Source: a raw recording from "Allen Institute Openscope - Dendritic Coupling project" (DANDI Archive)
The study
Awake, head-fixed mice, free to run on a wheel, watch Gabor-patch sequences or natural movies they were habituated to, whose patterns are violated in later sessions. The collection was made to test whether coupling between apical dendrites and somata of pyramidal neurons depends on how well visual input matches predictions.

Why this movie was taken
It is one excerpt of many, not chosen for its content, and may be uneventful. Male mouse 631188 (Rbp4-Cre;Camk2a-tTA;Ai93, 152 days), lateromedial visual area; two-photon GCaMP6f in layer 5 pyramidal neurons, brighter when calcium rises. Two planes recorded simultaneously: left, nominal 20 µm, aimed at apical dendrites; right, nominal 300 µm, aimed at cell bodies. Bright cells may ghost at the same spot in the other panel. 0 to 50.12 s, 160 frames, about 0.31 s apart, each averaging 3 raw frames (9.5 Hz), so brief events are blurred. Authors motion-corrected and denoised; contrast is fixed but separate per panel (gamma 0.7). Scale not recorded. Gabor sequences throughout (four 0.3 s images, 0.3 s blank, every 1.5 s); surprise sequences 7.8-13.5, 27.3-30.0 and 42.4-45.1 s. Recorded running speed is 0 throughout.

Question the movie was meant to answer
How does calcium activity in each plane vary over time, and does it differ between regular and surprise sequences or relate between the planes?

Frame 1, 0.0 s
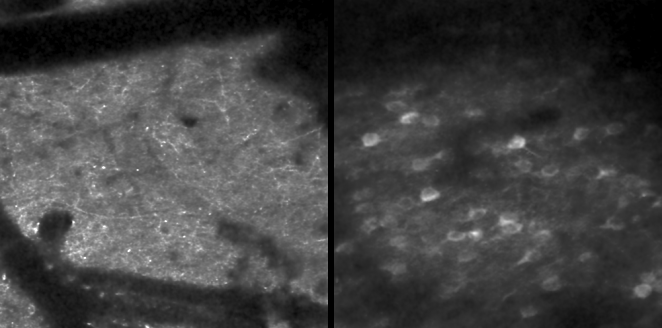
Layer 5 pyramidal neurons of the lateromedial visual area are filmed at two levels of their tree. The deep plane cuts through cell bodies, which gather mostly feedforward and local input and fire the output spikes. The shallow plane cuts through layer 1, where apical tufts branch among axons that, in cortex generally, bring feedback from higher areas. Tuft calcium can come from local synaptic or dendritic spikes, or from back-propagating somatic spikes. The experiment asks whether violating a learned Gabor sequence changes how these two compartments engage.

The mouse is stationary and the sequences are running. Many somata show GCaMP6f in a cytoplasmic ring around a darker nucleus, the usual pattern in healthy cells, and a few are brighter, one compact cell especially. Those may have recently fired, or may simply express more indicator or, if the nucleus is filled, be less healthy; one frame cannot separate these. In layer 1, thin dendritic segments and bright puncta stand out from a dense felt of unresolved processes. Unlabelled blood vessels cut through this felt, and the large one along the edge probably also shades the deep plane beneath it. No tuft can be traced to its own soma here, so coupling can be judged only between populations.

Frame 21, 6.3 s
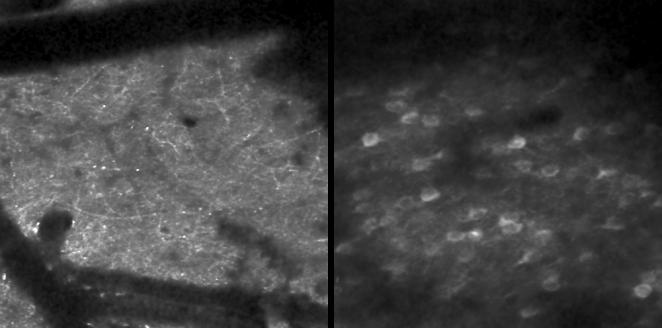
During these regular sequences, a few layer 5 neurons change individually on top of a small fluctuation shared by the whole tissue. The bright soma left of the central cluster and one in the upper cluster dim within the first second, then stay visible as rings. This fits GCaMP6f unbinding calcium after spikes fired before the movie began, so part of their initial brightness was probably activity, not just high expression. The thin process leaving another bright soma also fades, through falling calcium or a slight focus shift. A small central soma brightens at 2.5-2.8 s and again near 5.2 s, and a soma beyond the thin-process cell at 3.5 s, probably through brief bursts.

Both planes also rise together by about 6% between 1.9 and 2.5 s and then relax, probably because diffuse calcium in many unresolved processes changes at once. Within layer 1 only a short process stands out, at 3.8-4.1 s. The brightest puncta barely vary, so they more likely reflect persistent indicator or autofluorescence than ongoing signalling. This sparse activity is the baseline for the surprise sequences.

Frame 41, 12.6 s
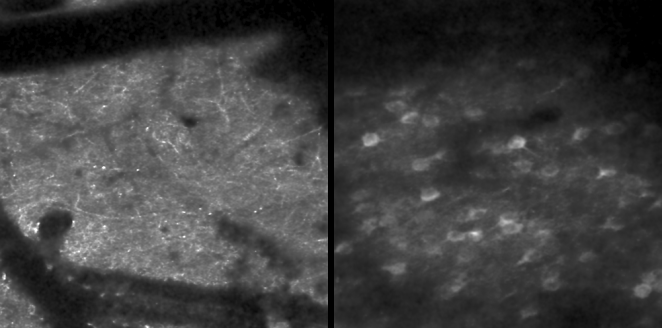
The surprise sequences, which begin at 7.8 s, do not recruit the layer 5 population together; a few neurons respond one at a time. Through 9.5 s no soma flares, and a cell at the edge of the central cluster, brightest around 7.3 s, dims. Two cells near the thin-process soma rise slightly at 9.8 s, and a small spot at 10.4 s. A soma that had been a faint patch then starts to light up at 11.3 s, peaks at 11.7 s and loses most of that signal by 12.0 s. That fast rise and decay fits a short spike burst reported by GCaMP6f. The outermost soma's neighbour rises weakly at the same time and has relaxed by 12.6 s, when a lower-edge cell is modestly brighter.

These events fall within the surprise block but start well after its onset, so one pass cannot distinguish a surprise response from spontaneous firing. In layer 1, one short branch flashes at 9.5-9.8 s with no strong somatic burst beside it, and the layer as a whole does not brighten with the soma at 11.7 s. The active cell's tuft may lie outside this view, so coupling remains untested.

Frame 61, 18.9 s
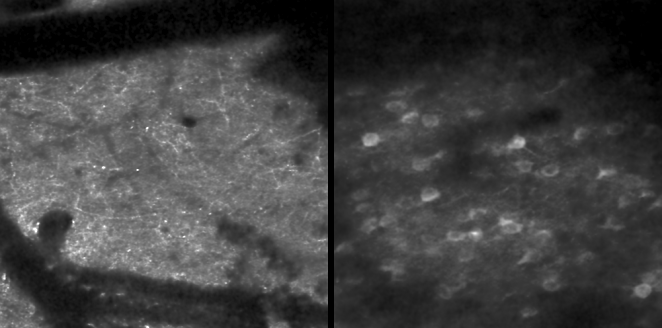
Layer 5 stays sparse as the surprise block ends at 13.5 s and regular sequences follow, with no visible population-wide drop or rebound. The soma that burst at 11.7 s keeps fading slowly to a faint patch by about 16.7 s, as calcium clears. The only clear new activity comes close together at 17.0-18.0 s: a cell at the far edge nearly doubles at 17.0-17.3 s, the angular far-side cell flares by about a third at 17.7 s for a single view, and a ring in the upper cluster strengthens at 17.7-18.0 s. Each rise and fall is quick enough for a brief spike burst. Their near-coincidence could reflect shared input or chance, and it comes more than 3 s after the last violation.

In layer 1, no branch flares with these somata and the bright puncta persist. Both planes dim together by about 4% near 18.3 s and then recover, so that dip is shared by the tissue and says nothing about coupling within one neuron.

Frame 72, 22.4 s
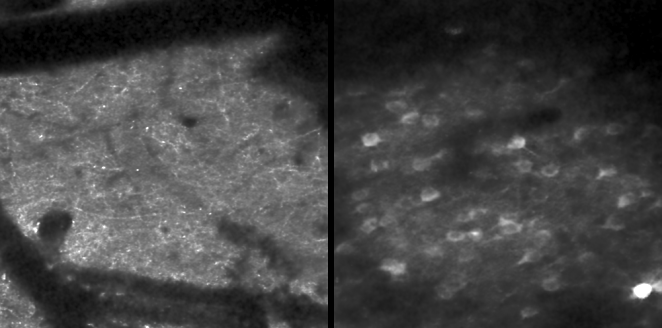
Layer 5 now shows its strongest activity so far, during ordinary sequences, so large somatic calcium transients here do not require surprise. At 20.2 s, the ringed cell right of the central bright soma flares, with a lower-left soma and a cell near the lower edge. At 20.5 s the outermost bright soma joins. By 20.8 s the first three are fading as another lower soma and one near the far side light up. The ringed cell is near baseline by 21.7 s, consistent with a short spike burst. The outermost soma instead fires twice: it peaks at 20.8 s, falls back by half by 21.4 s, then rises again and saturates the display at 22.1-22.4 s, when the lower-left soma also brightens a second time.

This near-coincidence could reflect shared visual or recurrent drive, but the ringed cell does not flare again at 21.8 s, at a similar phase of the next sequence. In layer 1 a short process flashes at 19.2-19.5 s, before the burst, and no comparable rise follows, so these bursts are not matched by a field-wide tuft signal; their own tufts remain unidentified.

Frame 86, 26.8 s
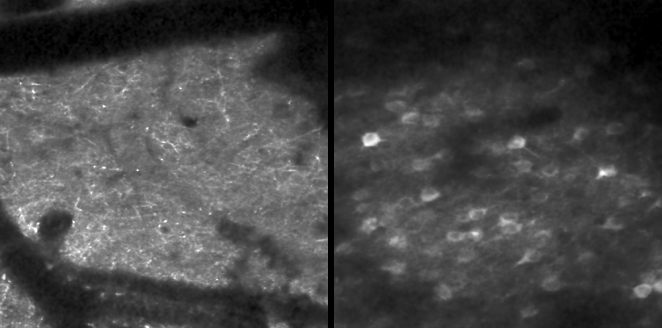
Layer 5 neurons keep firing one by one in the last regular sequences before the next surprise block. The outermost bright soma drops from saturation by 23.0 s and is a ring again by 24.0 s, so its large transient has ended. The compact bright soma fires in separate bouts: it flares at 23.3-23.6 s, relaxes by 24.6 s, and climbs again from about 26.2 s. An angular cell on the far side flares at 24.6 s, relaxes by 25.2 s and rises again at 26.8 s. Its peaks are about 2.2 s apart, at different phases of the 1.5 s sequence, so they are not simply locked to one image. The neighbour of the outermost soma flares at 24.9-25.2 s, and by 26.8 s two lower somata also brighten.

In layer 1, short processes light up at 24.9-25.2 s and are gone by 26.2 s, the clearest dendritic-type transients so far. They coincide with that neighbour's flare, but nothing shows they belong to one neuron. By 26.8 s both planes are rising together, layer 1 by roughly 7%, before any surprise has appeared.

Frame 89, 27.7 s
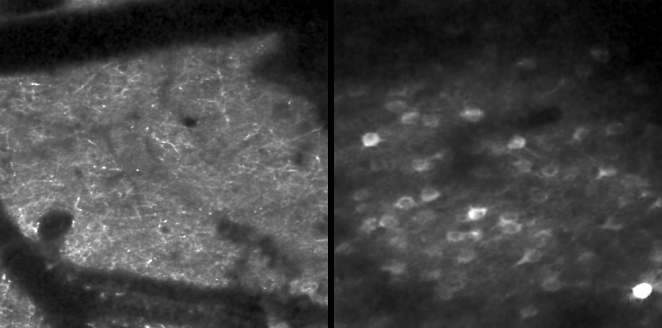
Layer 5 becomes busier around the switch to surprise sequences at 27.3 s, but the activity is staggered and starts before it. At 27.1 s the compact bright soma peaks and a ringed cell right of the central cluster lights up, then both fade by 27.7 s. By 27.4 s a cell in the upper cluster, the ringed and tapered cells of the left side and a faint soma at the upper far edge have joined. At 27.7 s the outermost soma jumps from ring to saturation in one step, probably a strong burst, while a central soma also peaks.

Layer 1 joins in two ways. Its whole felt brightens by about 8% at 27.1 s and is back near baseline by 27.7 s, in parallel with the deep plane, probably because many unresolved processes take up calcium together. On top of this, separate branches flash: one near the upper edge at 27.1 s, then several short processes at 27.4 s, mostly fading by 27.7 s. Tufts and somata may share drive here, but the overlap does not link individual cells. If, as in the published design, the fourth image carries the violation (PMC10860604), these events precede it.

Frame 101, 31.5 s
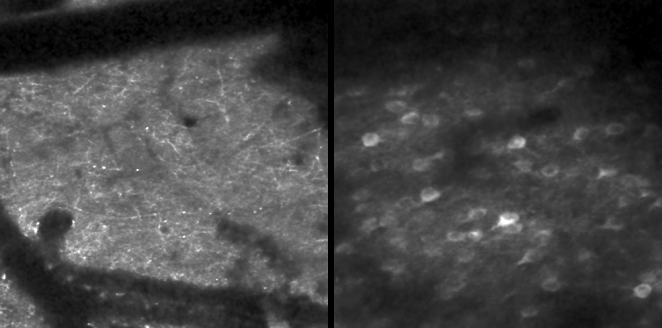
Layer 5 quiets through the rest of the surprise block instead of mounting a shared response. The central soma and upper-cluster cell that were bright at 27.7 s have fallen back by 28.4 s, while the outermost soma takes until about 30 s to return to a ring. A small second rise at 29.0 s interrupts its decline, so it probably kept spiking. Two lower somata brighten at 28.7 s and a faint cell near the compact bright soma at 29.6 s, which fits brief firing. No strong population rise follows the expected times of the fourth images, near 28.2 and 29.7 s; both planes only drift up by a few percent. The strongest new transient comes at 31.5 s, when one member of the central pair flares about 1.2 s into the first regular sequence.

In layer 1, the branches that flashed at 27.4 s are back to their starting level by about 28.1 s, well before the outermost soma clears. One short process near the left edge flashes again at 28.7 s. The late somatic flare comes with a slight rise across layer 1, but no branch stands out with it.

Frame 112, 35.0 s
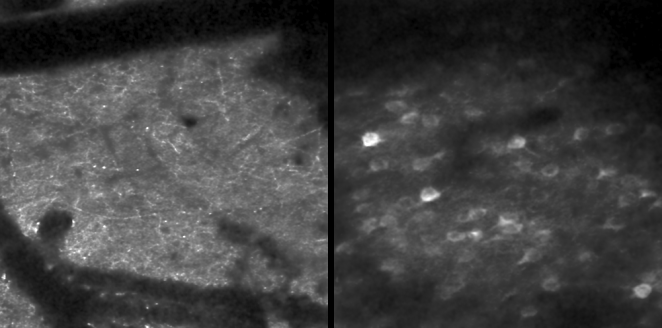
Layer 5 neurons again fire in staggered bursts during regular sequences, some as strong as any seen around the surprise blocks. The flaring member of the central pair falls back by 32.2 s, fitting a brief burst, and the population is then quiet at 32.8 s. The outermost soma saturates by 33.1 s, and a far-edge cell and a diffuse, probably out-of-focus soma brighten by 33.4 s. The far-edge cell peaks at 33.7 s, then the soma left of the central group and a smaller neighbour of the upper-left soma at 34.0 s, and the upper-left soma is bright at 35.0 s. The outermost cell is a ring again by 34.4 s, clearing faster than after 27.7 s and suggesting a shorter burst.

A new sequence starts near 33.3 s, but the outermost soma has already risen in the blank before it, so that image cannot have started its burst. In layer 1, several short processes beside the lower vessels flash at 33.1-33.4 s with the first somata, and one near the upper edge at 33.7 s. Layer 1 as a whole changes by only about 2%, so strong output still occurs without a field-wide tuft rise.

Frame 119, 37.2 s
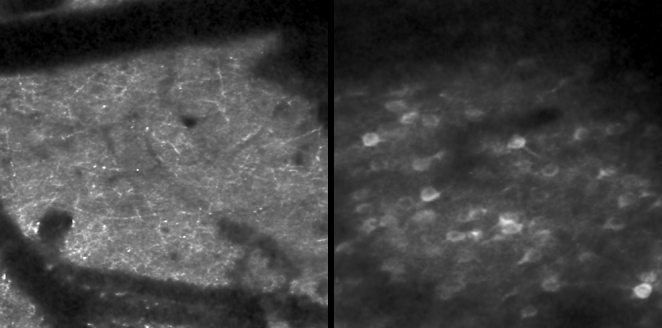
Layer 5 winds down from the preceding cluster of bursts, then begins to fire again at the end of this regular-sequence stretch. The upper-left soma drops from near saturation to a ring by about 35.9 s, while the soma left of the central group dims more gradually through 37.2 s. The slower decline suggests a larger calcium load or some continued spiking. During this decay, a blurred lower-left soma brightens at 35.3 s, and a cell above it flares at 35.6 s and is most of the way back by 36.2 s, so these were probably brief bursts.

The population is quiet at 36.6-36.9 s. At 37.2 s one of the central pair brightens along with the outermost soma. This comes about 0.9 s into a sequence, so common visual input is possible, but the previous sequence did not activate these cells at the same phase. Layer 1 shows no clear branch transient and changes by only 2-3% overall, so again no field-wide tuft signal accompanies somatic firing.

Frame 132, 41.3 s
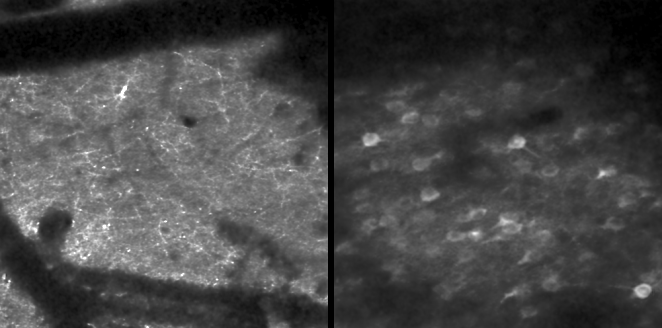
Three widely separated layer 5 neurons burst together during regular sequences, the closest coincidence of strong transients so far. After a quieter moment at 38.1 s, the upper-left soma, the soma with the thin process and the outermost soma all saturate at 38.5 s. Shared visual or recurrent input could explain this, though the surrounding sequences bring no such trio. The first two are fading by 39.1 s; the outermost stays saturated until about 40.0 s and is a ring again only near 41 s, suggesting a much longer burst.

In layer 1, several short processes and spots flash at 38.5 s and mostly fade by 39.1 s, with a rise of about 5% across the field that the deep plane shares. The hazy patch at 39.1 s matches the outermost soma's position, so it is probably its ghost. At 41.3 s, one short branch flares strongly, other branches brighten, and both planes rise by 8-9%, while the only clear somatic rises are in the angular far-side cell and a small lower process. The branch flare has no ghost source and could be a local dendritic spike or back-propagation from an unseen soma. It precedes the 42.4 s surprise.

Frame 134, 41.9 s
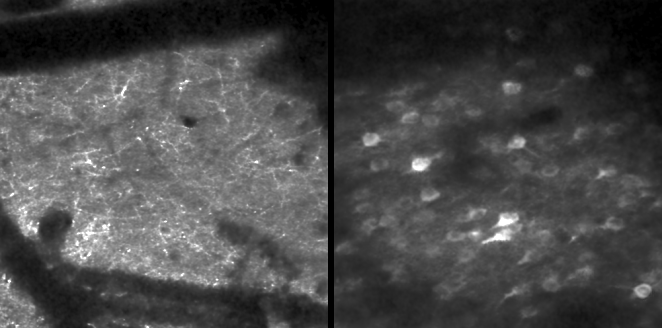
Layer 5 enters another burst while ordinary sequences are still running, about half a second before the surprise block, so this activity cannot be a response to the violation. By 41.6 s the upper cell of the central pair saturates, and the elongated cell just below it starts to brighten, saturating by 41.9 s. A tapered soma between the upper-left cell and this group then flares, and a few somata toward the upper edge brighten. The staggered recruitment probably reflects shared visual or recurrent drive reaching cells at slightly different times.

Layer 1 shows its strongest activity so far. Nearly the whole felt brightens, by about 13%, in step with the deep plane, while its persistent puncta keep their contrast, so many tuft processes probably take up calcium at once. The branch that flared at 41.3 s stays bright through 41.6 s and then fades, a process near the lower vessels lights up only at 41.6 s, and another brightens near the upper edge at 41.9 s. A left-side cluster of branches rises by 41.6 s, just before the tapered soma at the matching position flares. That order and the branched shape argue against a simple ghost, making this a candidate tuft-soma pair, though nothing traces them to one neuron.

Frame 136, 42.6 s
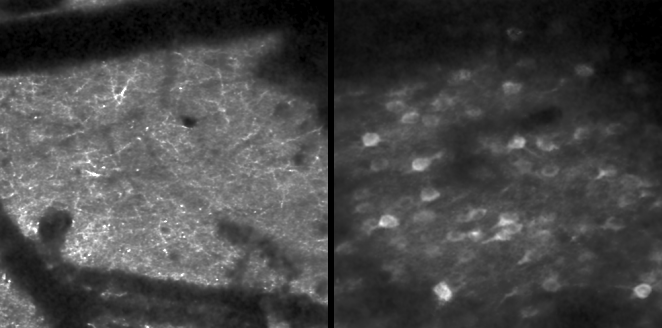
Layer 5 activity passes to other neurons as the surprise block begins at 42.4 s, continuing a burst that was already under way. The upper cell of the central pair dims by 42.2 s and the elongated one by 42.6 s, while the tapered soma also relaxes, consistent with calcium clearing after brief bursts. A lower-edge soma appears abruptly at 42.2 s and brightens further, so its rise probably started before the block. By 42.6 s a left-side soma and weaker cells near the upper cluster and beside the central bright soma have joined. If the violation is in the fourth image, near 43.3 s, none of this reflects it.

Layer 1 remains about 10% above baseline across the field. The branch that flared at 41.3 s belongs to a forked dendrite; it had been fading, but by 42.6 s both arms brighten together, suggesting calcium entry across the branch point, from a local spike or back-propagation. The left-side branches shrink to one bright segment as the tapered soma dims; this parallel decay fits the candidate pair but could be coincidence. Patches over the lower vessel match the lower-edge soma, so are probably its ghost.

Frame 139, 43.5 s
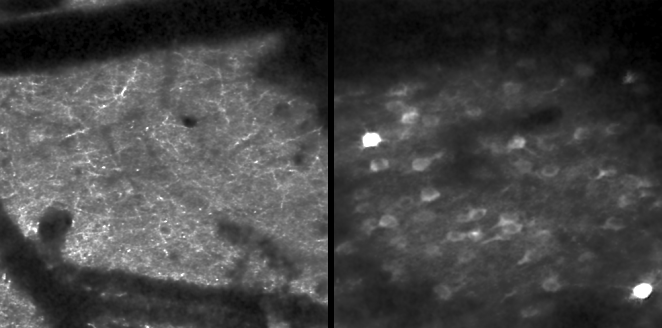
Layer 5 hands activity to another pair of neurons while the first surprise sequence plays. The lower-edge soma is already dim by 42.9 s, and the left-side soma peaks then and falls by 43.2 s. The upper-left and outermost somata rise sharply at 43.2 s and saturate by 43.5 s, probably from strong spike bursts. A ringed cell below the upper-left one brightens modestly, and a small far-edge cell appears. The strong rises are visible about when the fourth image is expected, near 43.3 s, probably too early for the violation to have started them, although each view averages 0.3 s. The same two somata also saturated together at 38.5 s during regular sequences.

In layer 1, the field-wide signal peaks again at about 13% at 42.9 s and then declines. Both arms of the forked dendrite peak at 42.9 s, then the signal retreats mainly to one arm, suggesting branch-specific calcium clearance or renewed local input. A separate left-side process brightens by 43.5 s, away from the saturated somata's ghost positions. The left-side branches over the tapered soma brighten again slightly at 42.9 s, just as that soma does, and both fall by 43.2 s, which strengthens that candidate pair.

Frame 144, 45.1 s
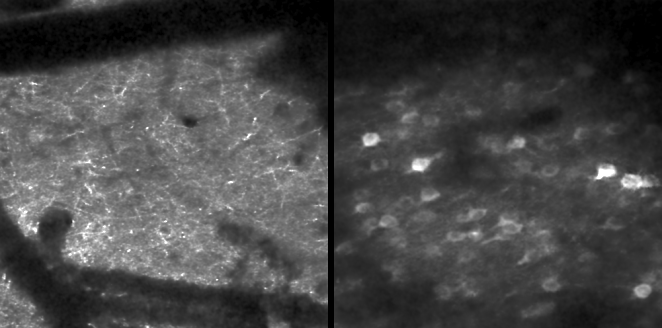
Layer 5 falls from its paired burst into a brief lull, then recruits a different trio as the second surprise sequence ends. The outermost soma is clearing by 44.1 s and is a ring at 45.1 s, while the upper-left soma dims more slowly, probably through continued spiking. Its ringed neighbour and upper-cluster cells brighten only briefly at 43.8 s, so no broad response follows the first expected violation. By 44.8 s the angular far-side cell rises, and by 45.1 s it flares with its neighbour and the tapered soma. This timing fits the second fourth image, near 44.8 s, but the angular cell also flared during regular sequences, so spontaneous or shared drive remains possible.

In layer 1, the left-side process peaks at 43.8 s and fades. A small soma directly beneath it peaks in the same view, and the process is far too bright and thin to be that cell's ghost, so this is a second candidate pair. From 44.8 s the whole layer brightens again, by about 10%, with several short branches. The branches over the tapered soma light up with it for a third time, more strongly than most ghosts here, so tuft and soma of one neuron may be firing together.

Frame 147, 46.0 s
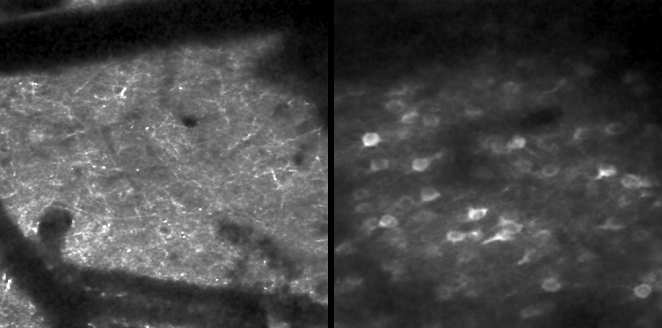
Layer 5 shuts down the trio that fired at the end of the surprise block and, as regular sequences restart at about 45.4 s, passes activity to other neurons. The tapered soma, the angular cell and its neighbour all lose signal after 45.4 s, the neighbour returning to a ring by 46.0 s while the angular cell keeps more, as expected when GCaMP6f clears after bursts. A lower-left soma is bright at 45.4-45.7 s and then dims. At 46.0 s the elongated cell of the central group brightens again, as it did before the surprise block, but with a different partner: a ringed cell to its upper left that stayed quiet then, while the earlier partner is now quiet. The same neuron can thus be recruited in different company, which argues for varying shared input over a fixed pair.

In layer 1, most short branches active at 45.1 s fade by 45.7 s. By 46.0 s the whole layer rises again, by about 12%, the forked process near the upper edge strengthens and a right-side branch lights up. That branch overlies the angular cell's position but rises while the cell dims, so it is probably a real dendritic signal, not a ghost.

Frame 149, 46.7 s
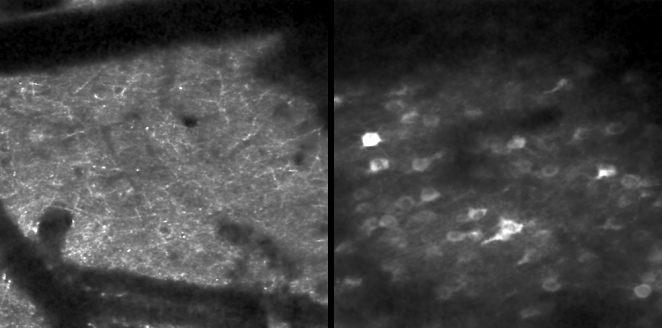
Layer 5 builds another staggered burst late in the first regular sequence after the surprise block. The upper-left soma, already bright at 46.0 s, saturates by 46.3 s and stays there, while its ringed neighbour strengthens by 46.7 s. In the central group, the upper-left ringed cell and the elongated cell both peak at 46.3 s. The ringed one then drops back, and the soma adjoining the elongated cell lights up next, so activity moves between close neighbours within about 0.3 s. Local recurrent drive could do this, as could shared input reaching cells with different thresholds. The angular far-side cell also rises again at 46.3 s, one view after the branch above it. The soma with the thin process and a lower-left cell dim meanwhile, so this is not a general rise.

Layer 1 runs slightly ahead and then falls: its field-wide signal, about 12% at 46.0 s, is 9% at 46.3 s and almost gone at 46.7 s, when the right-side branch and the forked process have also faded. Somatic firing thus outlasts the tuft signal, through later spikes or slower clearance in the larger compartment.

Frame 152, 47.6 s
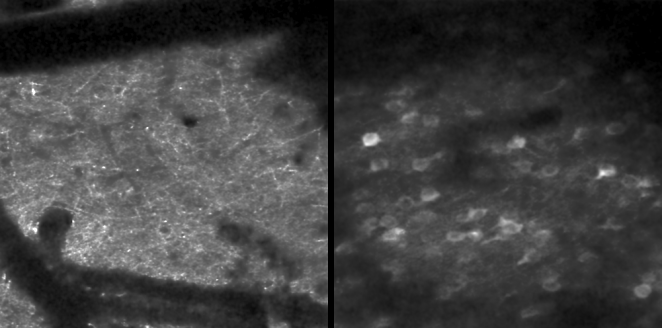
Layer 5 lets its latest burst subside early in the second regular sequence after the surprise block, with one cell firing late. The elongated cell, the soma adjoining it and the ringed neighbour of the upper-left soma lose most of their extra signal by 47.0 s, as expected after brief bursts. The upper-left soma declines more gradually and is still bright at 47.6 s, suggesting a larger calcium load or some continued spiking. A lower-left soma rises faintly at 47.0 s, peaks at 47.3 s and is already dimming at 47.6 s, when a small far-edge cell brightens modestly.

In layer 1, a short right-side branch flares at 47.3 s and is gone at 47.6 s, while a small upper-left process brightens at 47.3 s and persists. Neither overlies the lower-left soma, and the angular cell nearest the right-side branch rises only slightly, so both are probably real dendritic signals. The layer as a whole is at baseline. The branches coincide with that somatic peak, but shared input or chance could explain this as well as coupling within one neuron.

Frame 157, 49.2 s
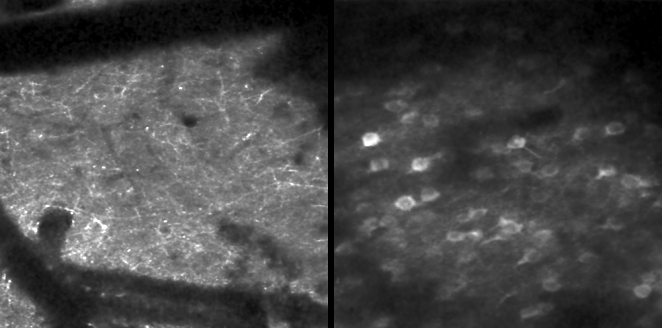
Layer 5 passes through a lull and then fires again, this time with layer 1, during regular sequences. The lower-left soma has faded by 47.9 s, and the upper-left soma dims through 48.5 s, as does the angular cell. A lower-edge soma is the main exception, brightening at 47.9-48.2 s. The upper-left soma then rebrightens at 48.9-49.2 s, probably renewed spiking. At 49.2 s the tapered soma and a previously faint ringed cell below it flare within one view, and two far-side rings strengthen modestly.

Layer 1, at baseline until then, brightens by about 12% across nearly the whole field within one view at 49.2 s, about twice the rise in the deep plane. Several separate branches stand out: near the upper edge, on the right, and beside the lower vessel bulge. The ringed cell may add a ghost near that bulge, but branches elsewhere have no matching flaring soma. Shared input to many tufts, or back-propagation from several cells, could produce this. It comes about 0.8 s into an ordinary sequence, so joint tuft and somatic activation does not require surprise.

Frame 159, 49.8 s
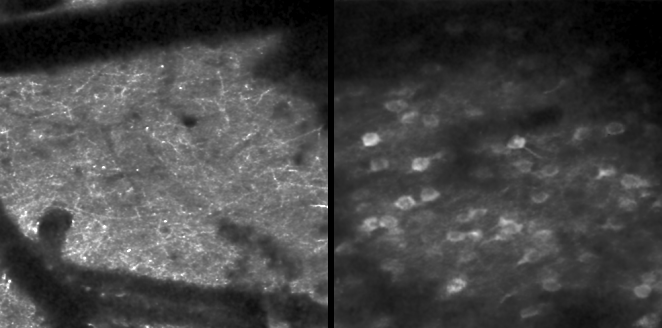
Layer 5 passes its last burst to new neurons at the end of a regular sequence, just before the next begins near 49.9 s. The tapered soma and the ringed cell below it peak at 49.5 s with a far-side cell, then lose much of their signal by 49.8 s, as expected once spiking stops. By then a barely visible soma near the lower edge has flared and two adjoining lower-left somata have brightened together, perhaps through local recurrent input.

In layer 1, the field-wide signal stays near 13% at 49.5 s and falls to about 7% by 49.8 s. The upper branch peaks at 49.5 s and fades with the processes beside the vessel bulge, roughly paralleling the falling somata. A right-edge branch instead strengthens through 49.8 s with no flaring soma at its ghost position, so it is probably a real dendritic signal.

So far, layer 5 has fired in staggered bursts during both sequence types, with no consistent surprise response. Diffuse layer 1 calcium rises and falls with the deep plane, which suggests shared drive or common activity, but untraced branches leave coupling within individual neurons unresolved.

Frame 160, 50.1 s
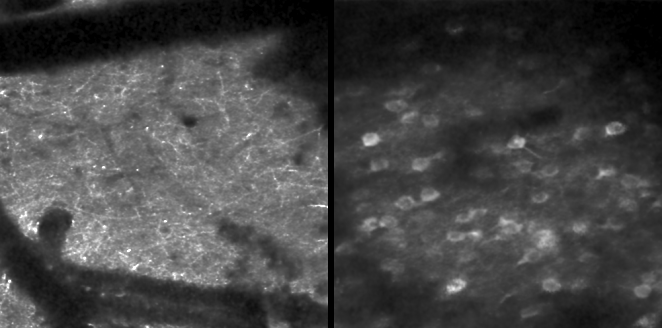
Layer 5 hands activity to yet another set of neurons as the movie ends, about 0.2 s into a regular sequence. A far-side cell that was a faint ring flares within one view. A large, blurred soma beside the central group, probably lying out of the focal plane, also brightens strongly, as do a smaller cell to its right and a lower ringed soma. A faint soma near the upper edge appears too. Such abrupt rises suggest new spike bursts, perhaps from shared drive, but their decay falls outside the recording. The tapered soma and the ringed cell below it keep fading as calcium clears, while the lower-edge soma brightens further.

Layer 1 is active as well: it stands about 9% above baseline, the right-edge branch persists, and new short processes flash at the left edge and above the lower vessel. None overlies the newly flaring somata, so they are probably dendritic signals, not ghosts. Tufts and somata are thus active together here, although no branch can be assigned to one of these cells.

